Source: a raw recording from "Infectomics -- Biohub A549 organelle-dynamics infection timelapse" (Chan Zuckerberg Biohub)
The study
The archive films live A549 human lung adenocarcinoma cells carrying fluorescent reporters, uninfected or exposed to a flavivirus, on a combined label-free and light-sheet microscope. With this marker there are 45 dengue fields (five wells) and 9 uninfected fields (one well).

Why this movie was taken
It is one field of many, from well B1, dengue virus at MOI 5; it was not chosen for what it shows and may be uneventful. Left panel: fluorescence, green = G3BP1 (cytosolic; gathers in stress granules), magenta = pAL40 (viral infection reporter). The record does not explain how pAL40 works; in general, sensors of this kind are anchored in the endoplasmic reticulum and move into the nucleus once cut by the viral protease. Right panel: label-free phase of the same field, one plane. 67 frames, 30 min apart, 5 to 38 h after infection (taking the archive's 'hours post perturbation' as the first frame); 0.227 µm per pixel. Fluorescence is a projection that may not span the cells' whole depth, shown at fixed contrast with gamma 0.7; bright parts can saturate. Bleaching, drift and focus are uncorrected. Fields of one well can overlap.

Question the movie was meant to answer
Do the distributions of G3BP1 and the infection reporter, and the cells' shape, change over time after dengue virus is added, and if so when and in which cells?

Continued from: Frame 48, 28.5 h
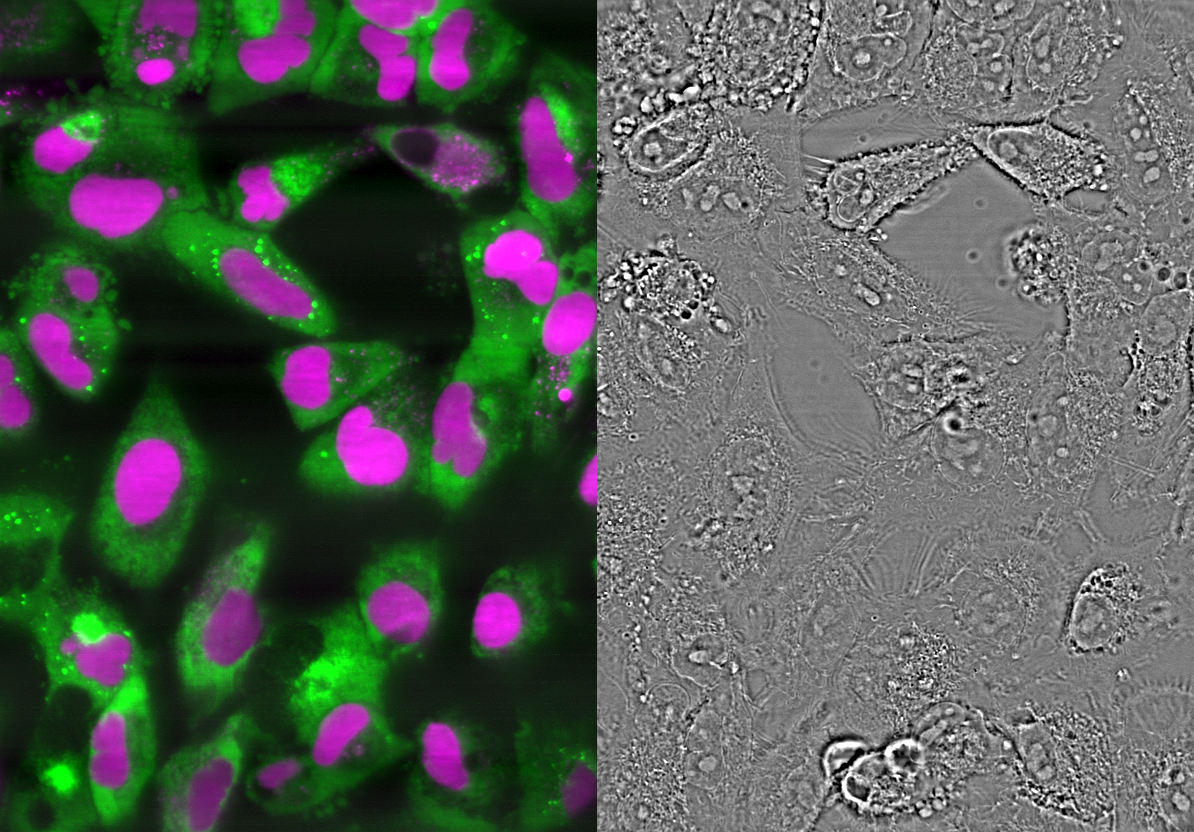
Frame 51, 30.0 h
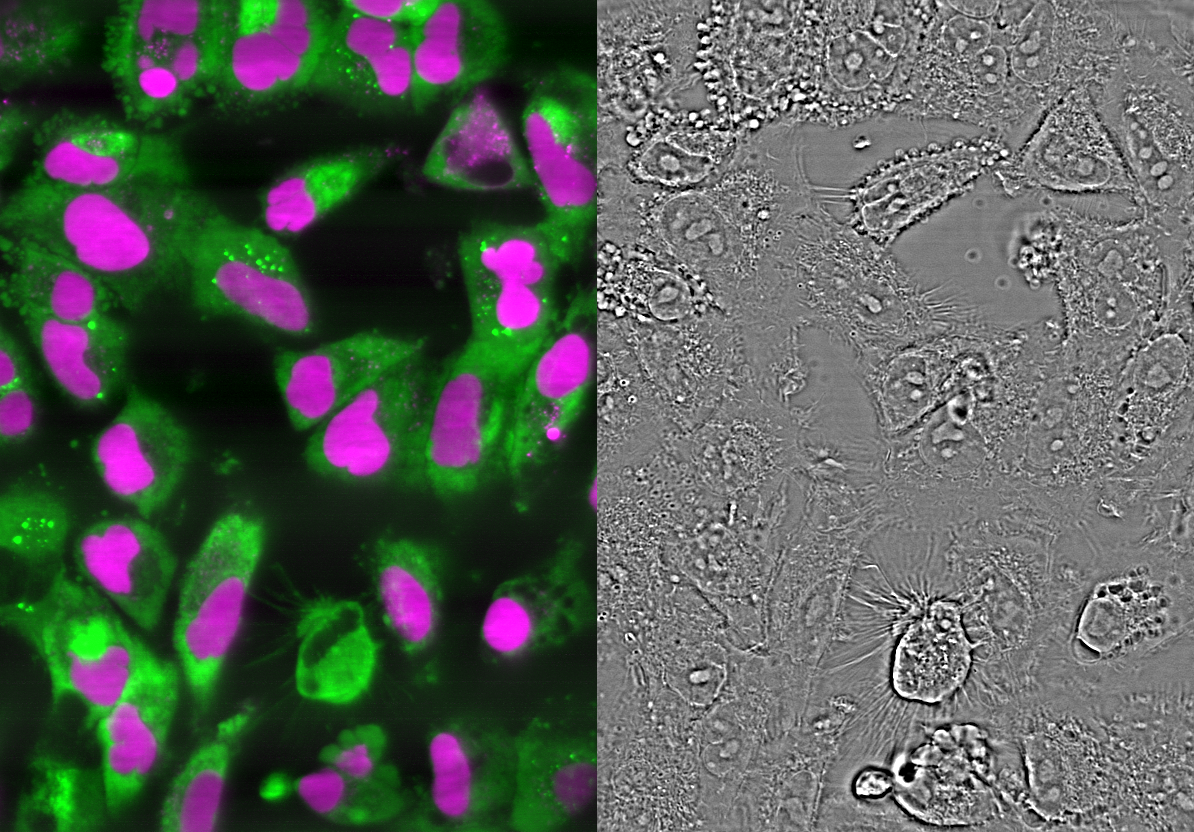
Mitosis resumes, ending the lull, so probable viral protease activity still does not exclude division at 30 h. The large cell left of centre, with an intense pAL40 nucleus, is rounded by 29.0 h with reporter spread through its cytoplasm. By 29.5 h it has split, and by 30.0 h both daughters have bright nuclei again, consistent with re-import of soluble reporter. The formerly dim lower-left sibling now has a strong nuclear signal too, gained without dividing, which fits delayed cleavage rather than a defective reporter.

The cell below centre with little pAL40 breaks its G3BP1 mottle into many small foci by 29.5 h, then contracts onto retraction fibres by 30.0 h with smoother G3BP1. A band without G3BP1 crosses it: a metaphase plate is possible, but its interior is packed with refractile vesicles, so a nucleus squeezed aside in a failing cell fits as well. The nuclei below belong to other cells, supporting "pAL40-poor". One of those cells develops large blebs around a shrunken pAL40 body, suggesting apoptosis; the nucleus touching it belongs to an intact neighbour.

Stress-granule-like foci persist in two pAL40-bright cells, gathering to one side of the nucleus in the cell above centre, so the response looks sustained. The blebbing cell at left keeps its nucleus, weakening the death reading. The upper spindle cell reshapes but its nucleus stays dark.

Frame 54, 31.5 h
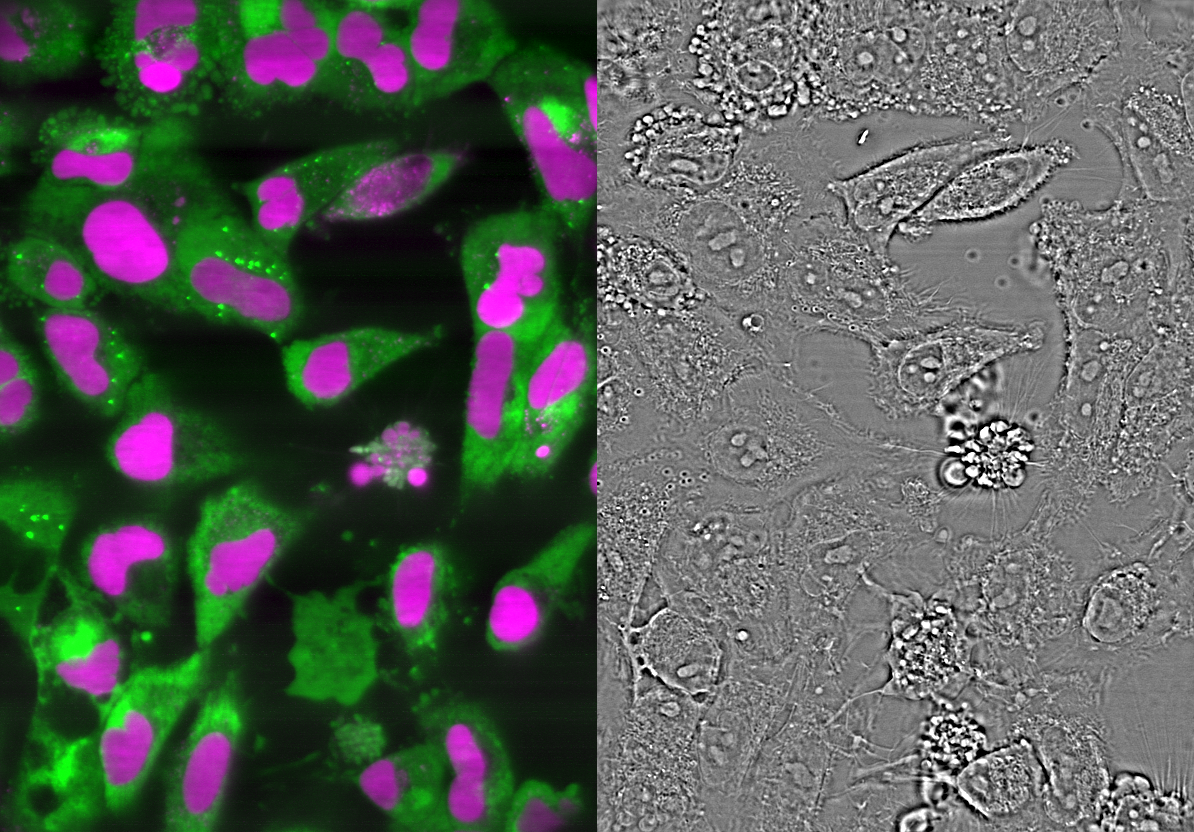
Apoptosis probably claims another cell with strong nuclear pAL40. The right-central cell with the heart-shaped nucleus is still spread at 31.0 h, though its nucleus bulges and retraction fibres fringe it. By 31.5 h it is a shrunken cluster of blebs with round pAL40 bodies, probably nuclear fragments. The one or two compact G3BP1 foci it carried at 27.0-28.5 h had gone by 29.0 h, so stress-granule-like condensation need not be present when a cell dies; a viral cause remains unproven. Condensation is meanwhile starting elsewhere: the blebbing cell at left, with G3BP1 almost free of foci until 30.5 h, is studded with small foci by 31.0 h.

The pAL40-poor cell loses its G3BP1-free band by 30.5 h but makes no visible daughters. By 31.5 h it is a spiky body full of refractile granules without a clear nucleus, so failed mitosis or death is likely. Below it, the blebbing corpse dims and separates from the intact pAL40-positive cell beside it.

The upper spindle cell slides alongside the compact cell, whose juxtanuclear G3BP1 patch spreads into diffuse signal and small foci as it flattens. That argues against a fixed aggregate. The spindle's dark nuclear area shrinks by 31.5 h, from either late cleavage or overlying reporter. Foci above centre persist.

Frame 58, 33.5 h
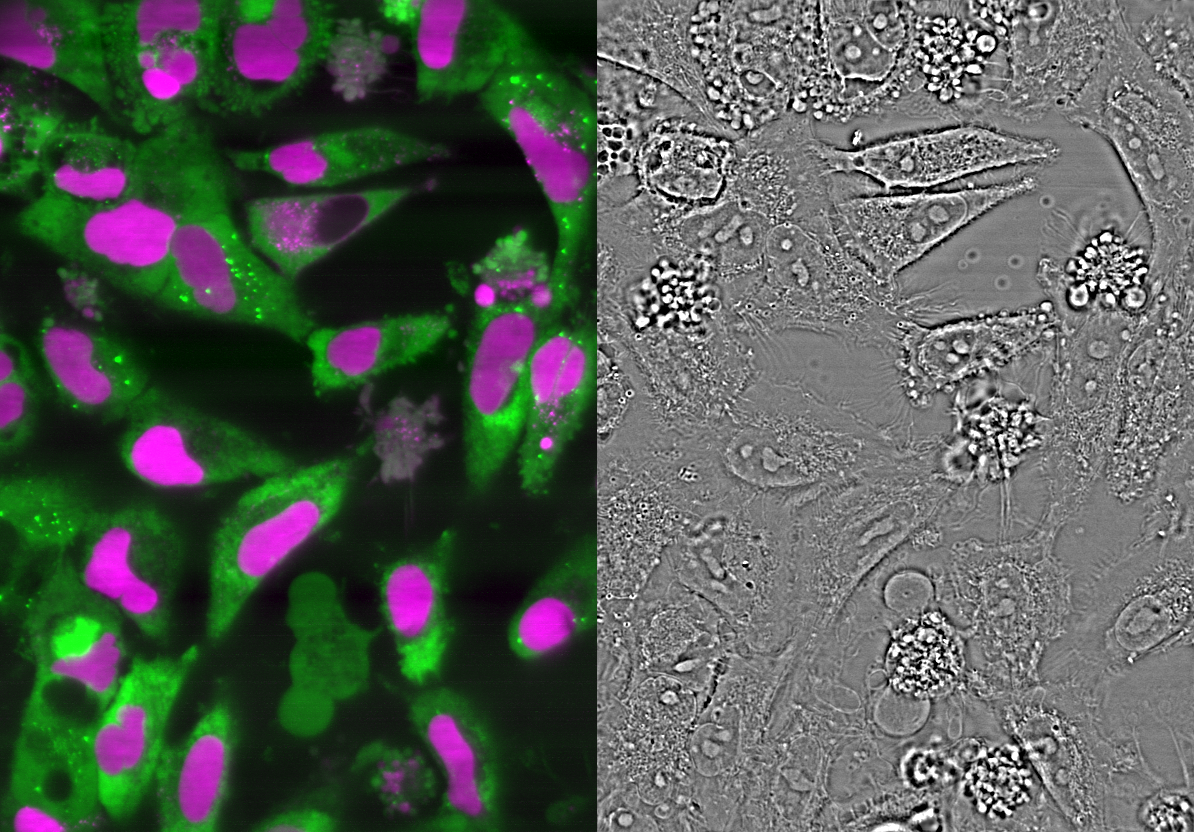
Death accelerates among cells with probable viral protease activity, with four becoming blebbed corpses within two hours, probably by apoptosis. A top-edge cell and the cell beside the older lower corpse collapse by 32.5 h, the blebbing cell at left by 33.0 h, and the upper right-margin cell by 33.5 h, its lobed nucleus replaced by round pAL40 bodies. All four carried G3BP1 foci beforehand: since 28.0 h at the right margin, since 31.0 h at left, in the last half hour in the lower cell, and only as fine specks at the top edge. Failed recovery from translational stress may therefore accompany these deaths, though order does not prove cause. Uninfected fields of the same experiment show few or no such collapses at these hours, so the infection is probably turning cytopathic.

The pAL40-poor cell dies differently: smooth G3BP1-filled balloons swell from its rounded body by 33.0 h, suggesting failing volume control, as in necrosis.

G3BP1 condensation persists above centre. In the upper-right cell, a juxtanuclear patch is replaced by scattered foci between 33.0 and 33.5 h, consistent with stress-granule assembly.

The upper spindle nucleus is plainly dark again from 32.0 h, so its apparent filling at 31.5 h was probably overlying reporter, not late cleavage. No mitosis is evident.

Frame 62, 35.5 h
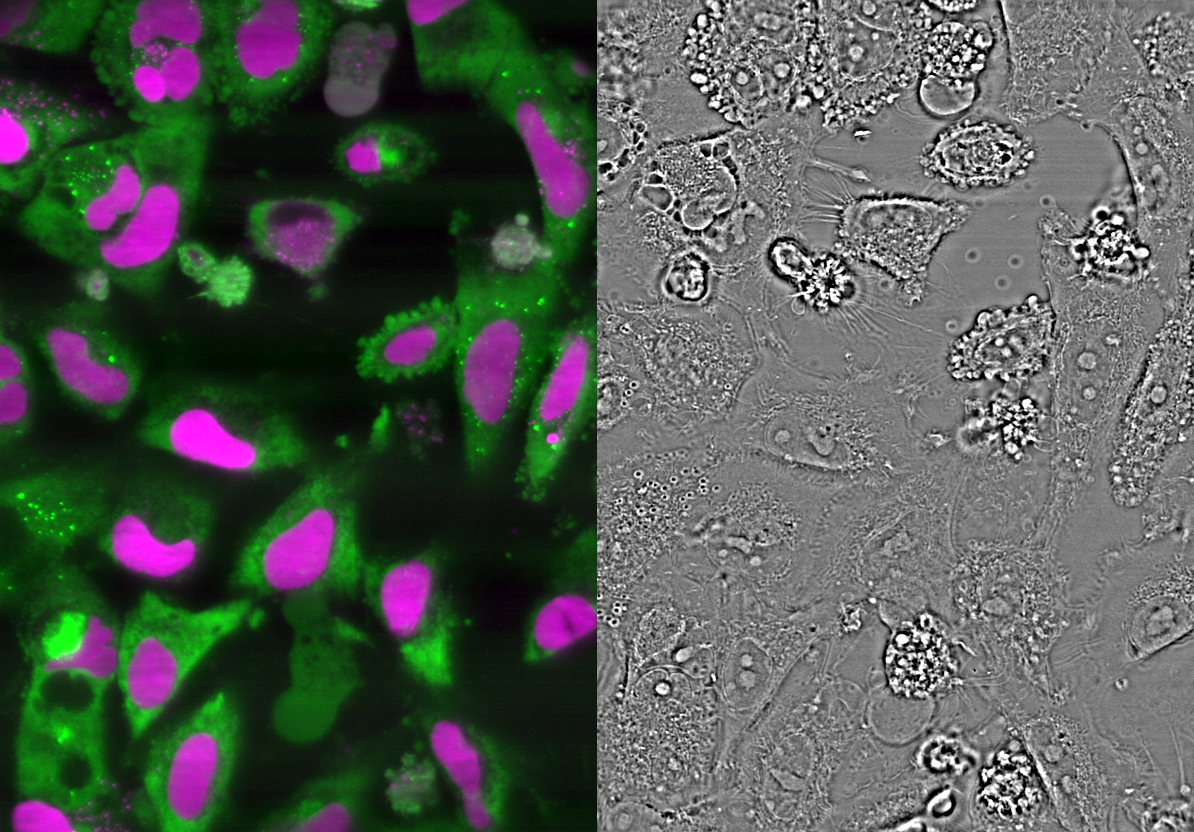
Sustained G3BP1 condensation ends in death for the cell above centre, whose stress-granule-like foci had lasted about ten hours. At 34.0 h it is still flat, with foci around a pAL40-positive nucleus. By 34.5 h it is a ball of G3BP1-filled blebs without that nucleus, and by 35.0 h it has shrunk further, probably by apoptosis. Like the cells that collapsed in the previous two hours, it died with foci, but the interval from first foci to death ranges from half an hour to ten hours, and some earlier cells died after their foci had gone. Prolonged translational stress may contribute without setting the time of death.

Older corpses probably progress to secondary necrosis. The central one balloons by 34.0 h, dims as it swells by 34.5 h, then loses the balloon; the top-edge corpse balloons by 35.5 h.

The right-margin cell beneath a corpse gains foci from 34.5 h, clearly by 35.0 h, as its juxtanuclear G3BP1 patch fades, fitting new granule assembly. The cell to its left blebs, smooths and blebs again with its nucleus intact. The compact cell rounds and its patch sharpens, favouring thickness. The contracted spindle cell's dark nucleus becomes partly obscured at 35.5 h, probably by overlying reporter.

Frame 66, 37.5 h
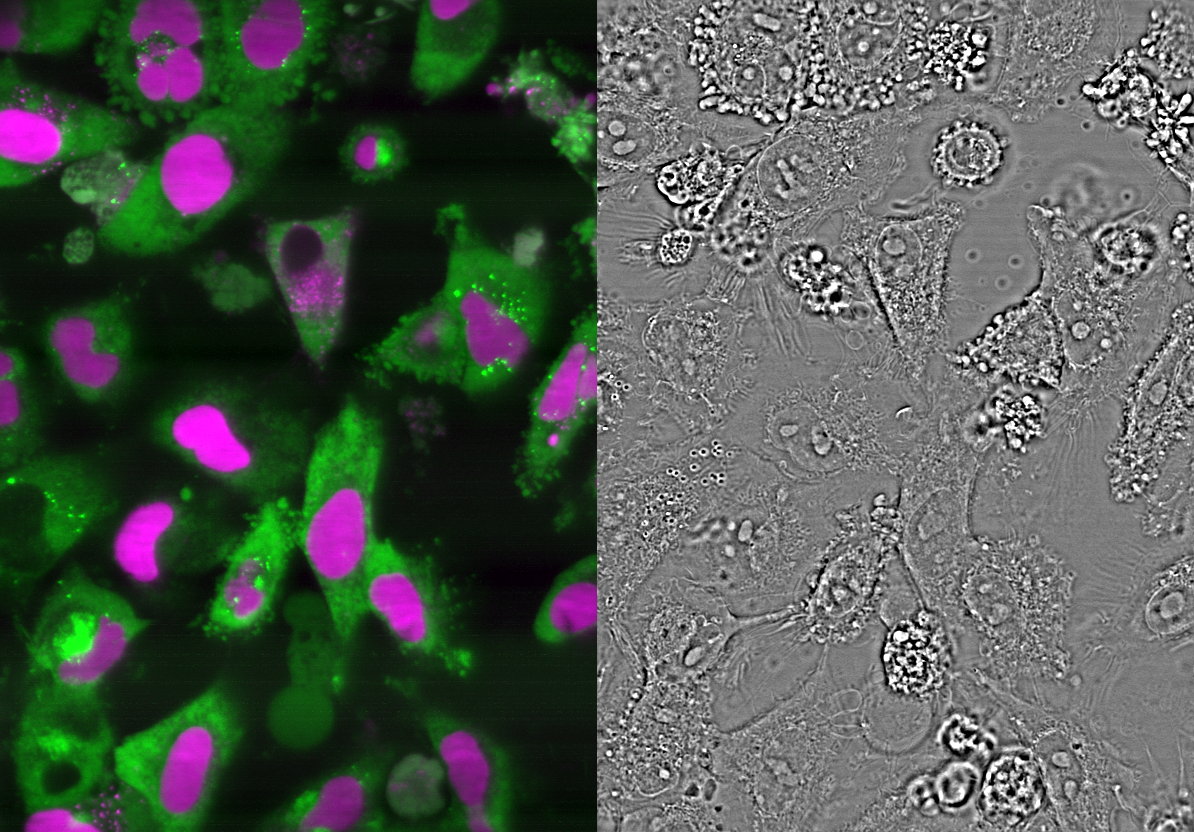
Two more cells with nuclear pAL40 and G3BP1 foci die, extending the link between lasting condensation and death without proving that one causes the other. The upper-right cell, whose foci arose around 33.5 h, contracts and blebs by 36.0 h and is a cluster with small pAL40 fragments by 36.5 h, probably apoptotic. The vacuole-filled upper-left cell holds its nucleus until 37.0 h, then shrinks to a pale remnant by 37.5 h. The top-edge corpse's balloon fades by 36.0 h, consistent with membrane rupture.

Translational stress is probably still spreading. The right-margin cell's foci grow and gather around its nucleus, fitting stress-granule coalescence. A lower-central cell gains foci by 36.5 h, then contracts and blebs by 37.5 h with mottled nuclear pAL40, perhaps early nuclear damage. The right-margin cell's left neighbour spreads and blebs again as its nuclear pAL40 dims; leakage or movement out of the imaged volume could explain that.

The spindle cell re-extends by 36.0 h, exposing a dark nucleus beside clustered reporter, so its earlier filling was overlap, not cleavage. No mitosis is evident.

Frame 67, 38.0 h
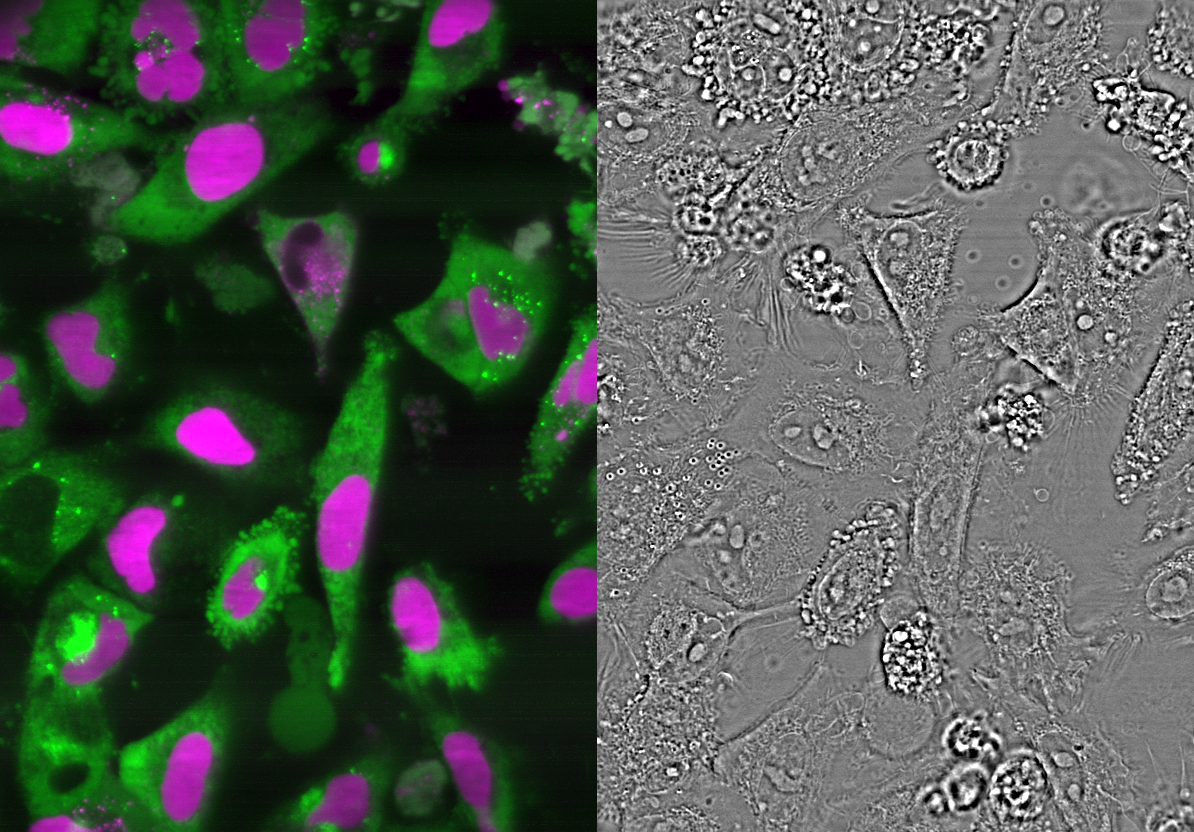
Translational stress and membrane blebbing persist without committing every affected cell to death. The lower-central cell still blebs around its whole edge, but its pAL40-positive nucleus is now a continuous oval and its G3BP1 foci have given way to one bright patch indenting it. Coalescing granules or crowded perinuclear cytoplasm could explain that. The mottling at 37.5 h was therefore probably indentation or overlying foci rather than early nuclear damage.

The right-margin cell keeps its perinuclear foci. Its left neighbour withdraws its blebs and spreads again with smooth G3BP1, so plasma-membrane rupture is unlikely to explain its dim nuclear pAL40. The elongated central cell stretches out, while its right-hand neighbour pulls away into a ruffled edge; both keep bright nuclei and no clear foci. A top cell reaches the rounded compact cell.

The spindle nucleus remains dark beside reporter puncta, so probable protease activation is still not universal at 38 h. No new death or mitosis is evident.

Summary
Dengue RNA is translated at the ER into a polyprotein cut partly by a viral protease. If pAL40 works like related sensors, that protease frees it to enter the nucleus. At 5 h, pAL40 lies mainly in cytoplasmic puncta beside dark or faintly hazy nuclei. Individual nuclei brighten from about 9 h, close to the 8 h onset of a similar reporter (PMC9640912), and most reporter-bearing cells have strong nuclear signal by 17.5 h; one sibling pair follows only after about 26 h, suggesting staggered infection. These cells still divide until about 30 h, releasing pAL40 in mitosis and regaining it in daughter nuclei within about half an hour.

G3BP1 stays mostly diffuse, but candidate stress granules appear in single cells from 15 h, more clearly at 19 h. Some fade within hours; others last about ten. This fits PKR-dependent stress signalling that begins after 12 h and peaks near 24 h in dengue-infected A549 cells (PMC10653888). Deaths that look apoptotic are scattered from 12 h, then cluster after 31.5 h, with some corpses ballooning and dimming as if their membranes fail. By 38 h the layer mixes spread, blebbing and dead cells, so infection is probably cytopathic.

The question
This movie largely answers it. pAL40 clearly moves from cytoplasm to nucleus, first in individual cells near 9–11 h and in most by 17.5 h (compare 5.0 and 17.5 h); one spindle cell remains dark-nucleated at 38 h. G3BP1 changes in a minority, as foci or juxtanuclear patches, mainly from 19 h (30.0 and 38.0 h). Cell shape changes throughout through division, migration and reversible blebbing, with most collapse after 31.5 h. Three uninfected fields from the same experiment keep largely dark nuclei, few G3BP1 foci and few corpses to 38 h, and one still shows divisions at 33–37 h, so these changes probably depend on dengue. They share one well, however, pAL40 cleavage was not measured directly, and the foci lack a second stress-granule marker. Saturation in the brightest nuclei also limits comparisons of late pAL40 intensity.

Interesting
1. Cells with nuclear pAL40 keep dividing, and daughters recover the signal quickly. They could therefore inherit cleaved reporter, making nuclear signal a record of past rather than current protease activity. The divisions are certain; inheritance is probable. Inhibiting NS2B-NS3 after activation and following daughters, alongside a cleavage-resistant reporter, would test it.

2. A spindle cell keeps a dark nucleus beside abundant pAL40 puncta to 38 h, among bright neighbours. It is a daughter of the cell that divided at 6 h, and its sister's nucleus was also dark when it left the field near 28 h. They may have escaped infection or restricted replication, or their reporter may be defective. The exclusion is fairly certain; the cause is unknown. Staining the same cell for viral RNA, NS3 and dengue receptors would help, with lineage tracking to ask whether the state is inherited.

3. G3BP1 forms scattered foci or patches indenting the nucleus, and one can replace the other. Most late deaths follow foci, by half an hour to ten hours, but earlier cells died after losing theirs or without clear foci. These may be stress granules and crowded replication regions; confidence is low. TIA1, double-stranded RNA and ER staining, ISRIB treatment and PKR knockout could separate them and test links to death.

